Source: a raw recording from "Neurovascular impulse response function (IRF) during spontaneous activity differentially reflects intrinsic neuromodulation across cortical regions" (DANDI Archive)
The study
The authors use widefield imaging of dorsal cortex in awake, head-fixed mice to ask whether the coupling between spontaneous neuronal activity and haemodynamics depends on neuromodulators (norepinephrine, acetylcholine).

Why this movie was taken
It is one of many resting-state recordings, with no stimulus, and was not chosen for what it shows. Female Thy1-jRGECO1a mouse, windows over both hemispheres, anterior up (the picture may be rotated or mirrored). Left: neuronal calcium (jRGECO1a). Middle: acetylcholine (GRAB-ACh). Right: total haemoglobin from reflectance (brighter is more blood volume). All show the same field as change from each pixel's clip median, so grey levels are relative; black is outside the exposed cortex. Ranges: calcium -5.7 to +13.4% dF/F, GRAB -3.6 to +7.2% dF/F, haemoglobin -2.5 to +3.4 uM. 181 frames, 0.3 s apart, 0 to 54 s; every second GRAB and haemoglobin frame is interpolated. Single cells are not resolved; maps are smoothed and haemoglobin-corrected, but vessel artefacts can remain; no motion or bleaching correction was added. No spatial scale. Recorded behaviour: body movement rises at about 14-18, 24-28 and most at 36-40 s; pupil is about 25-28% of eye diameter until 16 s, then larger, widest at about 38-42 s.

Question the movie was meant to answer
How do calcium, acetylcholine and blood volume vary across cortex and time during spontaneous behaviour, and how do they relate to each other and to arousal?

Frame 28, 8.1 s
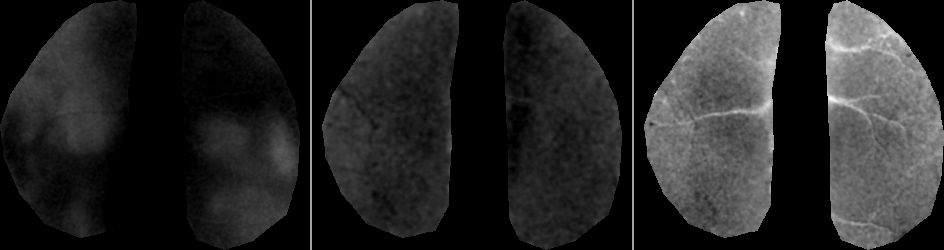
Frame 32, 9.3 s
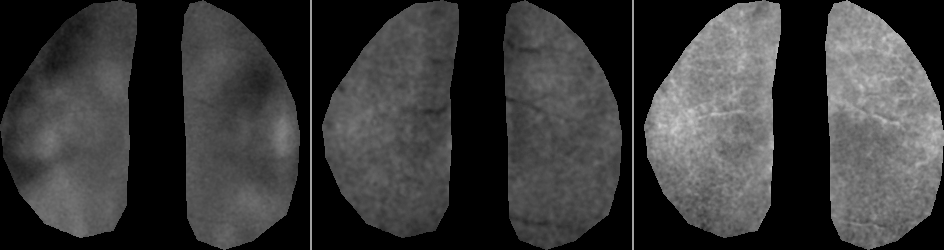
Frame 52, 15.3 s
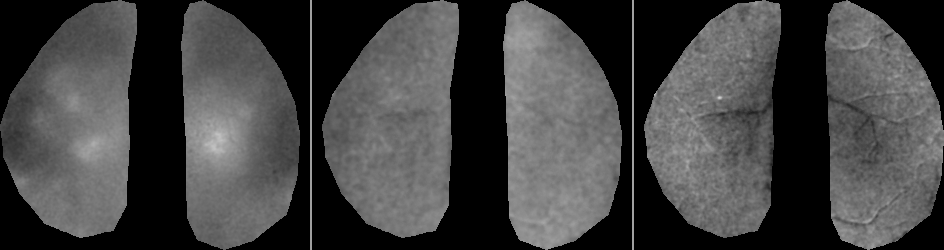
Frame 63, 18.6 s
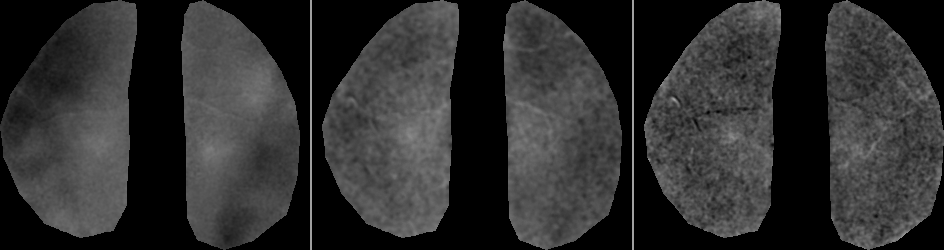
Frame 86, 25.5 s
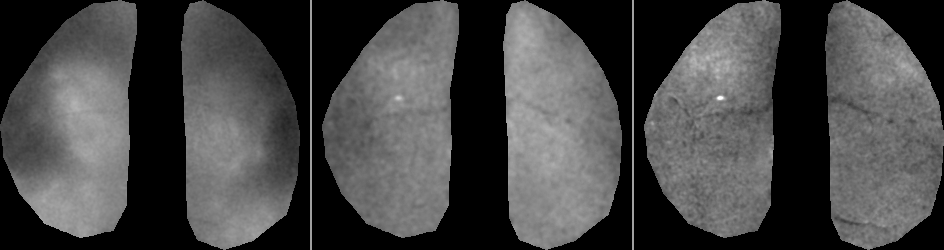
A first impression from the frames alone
Local coupling looks rectified: bursts fill tissue, equally localised calcium troughs do not visibly empty it. Seen: after the 49.2 s lateral burst a matching haemoglobin patch is clear at 50.7 s, and lateral filling also accompanies or follows the bursts near 9.0 and 12.3 s. The very deep lateral trough at 47.7 s, the paired lateral troughs at 24.6 s and the posterolateral troughs at 43.2 s leave no matching dark haemoglobin patch in the later frames shown (49.2, 25.5, 44.7 s). The broad collapse at 8.1 s is followed by tissue filling at 9.0-9.3 s. Inference: dilatory signals may track excursions above baseline more than pauses, or arterioles may sit near a tone floor. Short troughs and wider blood-volume swings could also hide a small decrease.

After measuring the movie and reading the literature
Blood volume does fall after local calcium dips
In six of six recordings of awake mouse cortex, patches that briefly go quiet lose a little blood about a second later, so it is not true that only bursts move blood, although quiet patches may move it somewhat less strongly than active ones.

What could not be settled comes first: the source paper could not be read, vessel tone was not measured, and raw cortex-wide signals give no clear answer. Raw post-trough intervals include zero in 5 of 6 movies, and unsubtracted models give negative trough gain in 4 of 6.

The first reader suggested that local calcium bursts fill cortex with blood while equally local troughs fail to empty it. The burst half holds: around 49.2 s local blood volume rises from -0.48 to +0.53 uM on the left, with smaller rises around 9.0 and 12.3 s.

The trough half mostly fails. Local blood volume falls after 4 of 5 named troughs, 3 of them in line with a linear prediction. The deep 47.7 s trough shows no net fall, but the same cortex bursts within 1-1.5 s and the linear kernel predicts none. The reader's comparison for 24.6 s came before the dip. These single events sit within larger swings and remain suggestive.

The stronger evidence is across six movies from five mice. Adding trough calcium to a burst-only model improves held-out prediction in 6 of 6, though slightly in three. Trough gain is positive in 6 of 6, at a mean of 60% of burst gain, where simulated rectified coupling gives 3% and linear coupling 105%. When no local burst came in the preceding 3 s, blood volume still falls in 6 of 6, more than a burst-only model predicts. The result does not depend on subtracting the cortex mean: trough gain stays positive with a ring surround (6/6), left-right differences (4/4), or global nuisance terms (6/6). In the main movie alone the ring control separates poorly, so its own verdict is weak.

A mild asymmetry remains: burst gain exceeds trough gain in 6 of 6, but in 3 of 4 with left-right differences. It exceeds linear surrogates (0.139 against a maximum of 0.087 noise-free, 0.114 with heavy noise). It barely helps prediction, clearly in one movie of six. Cause is untested.

Processing could matter. Clips are 54 s, decimated without checks for aliasing, 8-bit, smoothed and median-subtracted; mean subtraction can manufacture symmetric event averages. Clipping is rare. Residual haemoglobin correction or noise could produce part of the asymmetry, but would not readily produce a trough response peaking at 0.9 s (inference).

The nearest paper opened, PMC10592480, reports awake resting blood volume consistent with linear convolution of neural signal; PMC7556878 shows that silencing cortex constricts arterioles. New here is at most a modest sign-dependent gain, worth checking on the full ten-minute recordings.

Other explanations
1. Full rectification at baseline (about 5% for local signals): seen against by tests 1-4. For cortex-wide signals it is not excluded: with raw, unsubtracted data trough gain was negative in 4/6 movies, and with only global Hb removed it was about zero or negative in 3/6. Adding global calcium terms restores positive gain in 6/6.

2. Perfectly linear coupling (about 40%): best or equal prediction in most movies; adding 50% calcium noise moves the linear surrogates to 0.044 (maximum 0.114 against 0.139 observed).

3. Measurement-side asymmetry: residual haemoglobin correction, noise dilution of shallow dips, or calcium missing relevant activity. Noise explains part; the rest is untested. A supralinear indicator should give the opposite sign (inference).

4. Arousal or neuromodulators: asymmetry present in both low- and high-global-calcium halves and with local GRAB included (0.61). Norepinephrine was sensed in one movie only, so its role is untested.

5. Mean-subtraction artefact: real for event averages. Simulated rectified coupling gives trough/burst ratios of -0.69 to -1.13, so the reader's proposed refutation test cannot decide.

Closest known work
Nearest: PMC10592480 (opened in passages): awake widefield calcium and HbT; HbT correlates with a low-passed, delayed neural signal, called consistent with linear convolution with a gamma HRF. Same kind of preparation and, in essence, our main result. Left as new: only the separate gain for rises and falls.

PMC7556878 (opened in passages): awake mice; overall activity up or down moves basal arteriole diameter up or down, and muscimol constricts. Same: room below baseline. Differs: sustained drugs, not brief spontaneous troughs.

PMC10000915 (opened in passages): says many studies tie negative BOLD to activity below baseline. Differs: its own negative BOLD accompanied increased activity.

PMC8947624 (opened in passages): non-linearities mainly reported as ceilings. Differs: cerebellar slice; opposite sense.

PMC7290037 (opened in passages): gamma transfer function, olfactory bulb, odour-evoked.

PMC11177117 (opened in passages): widefield system with haemoglobin correction; no asymmetry in passages read.

PMC6284571 (opened): search words matched only the reference list.

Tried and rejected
- Event averages after mean subtraction (the reader's proposed test): look symmetric, but nearly so under simulated rectification too.
- Rectifying after mean subtraction: synthetic controls failed to separate.
- Raw event averages: trough intervals include zero in 5/6 movies, main +0.07. Raw models: trough gain negative in 4/6, held-out R2 often near zero or negative.
- Trough-only model in the better test predicts little in some movies (held-out R2 0.04 main, 0.01 other4).
- Main-movie control is weak: with ring subtraction, simulated rectified coupling still gives trough gain 0.201 there against burst 0.235, so the verdict rests on the other movies.
- Threshold sweep: no baseline with zero gain below it (lowest 0.048-0.27 at the 15th percentile), so no clear floor.
- Burst-only predictions also give some post-trough fall, so part of it is decay after bursts.
- Site-event counts (hundreds per movie) are not independent samples; movies are the unit for the 6/6 counts.

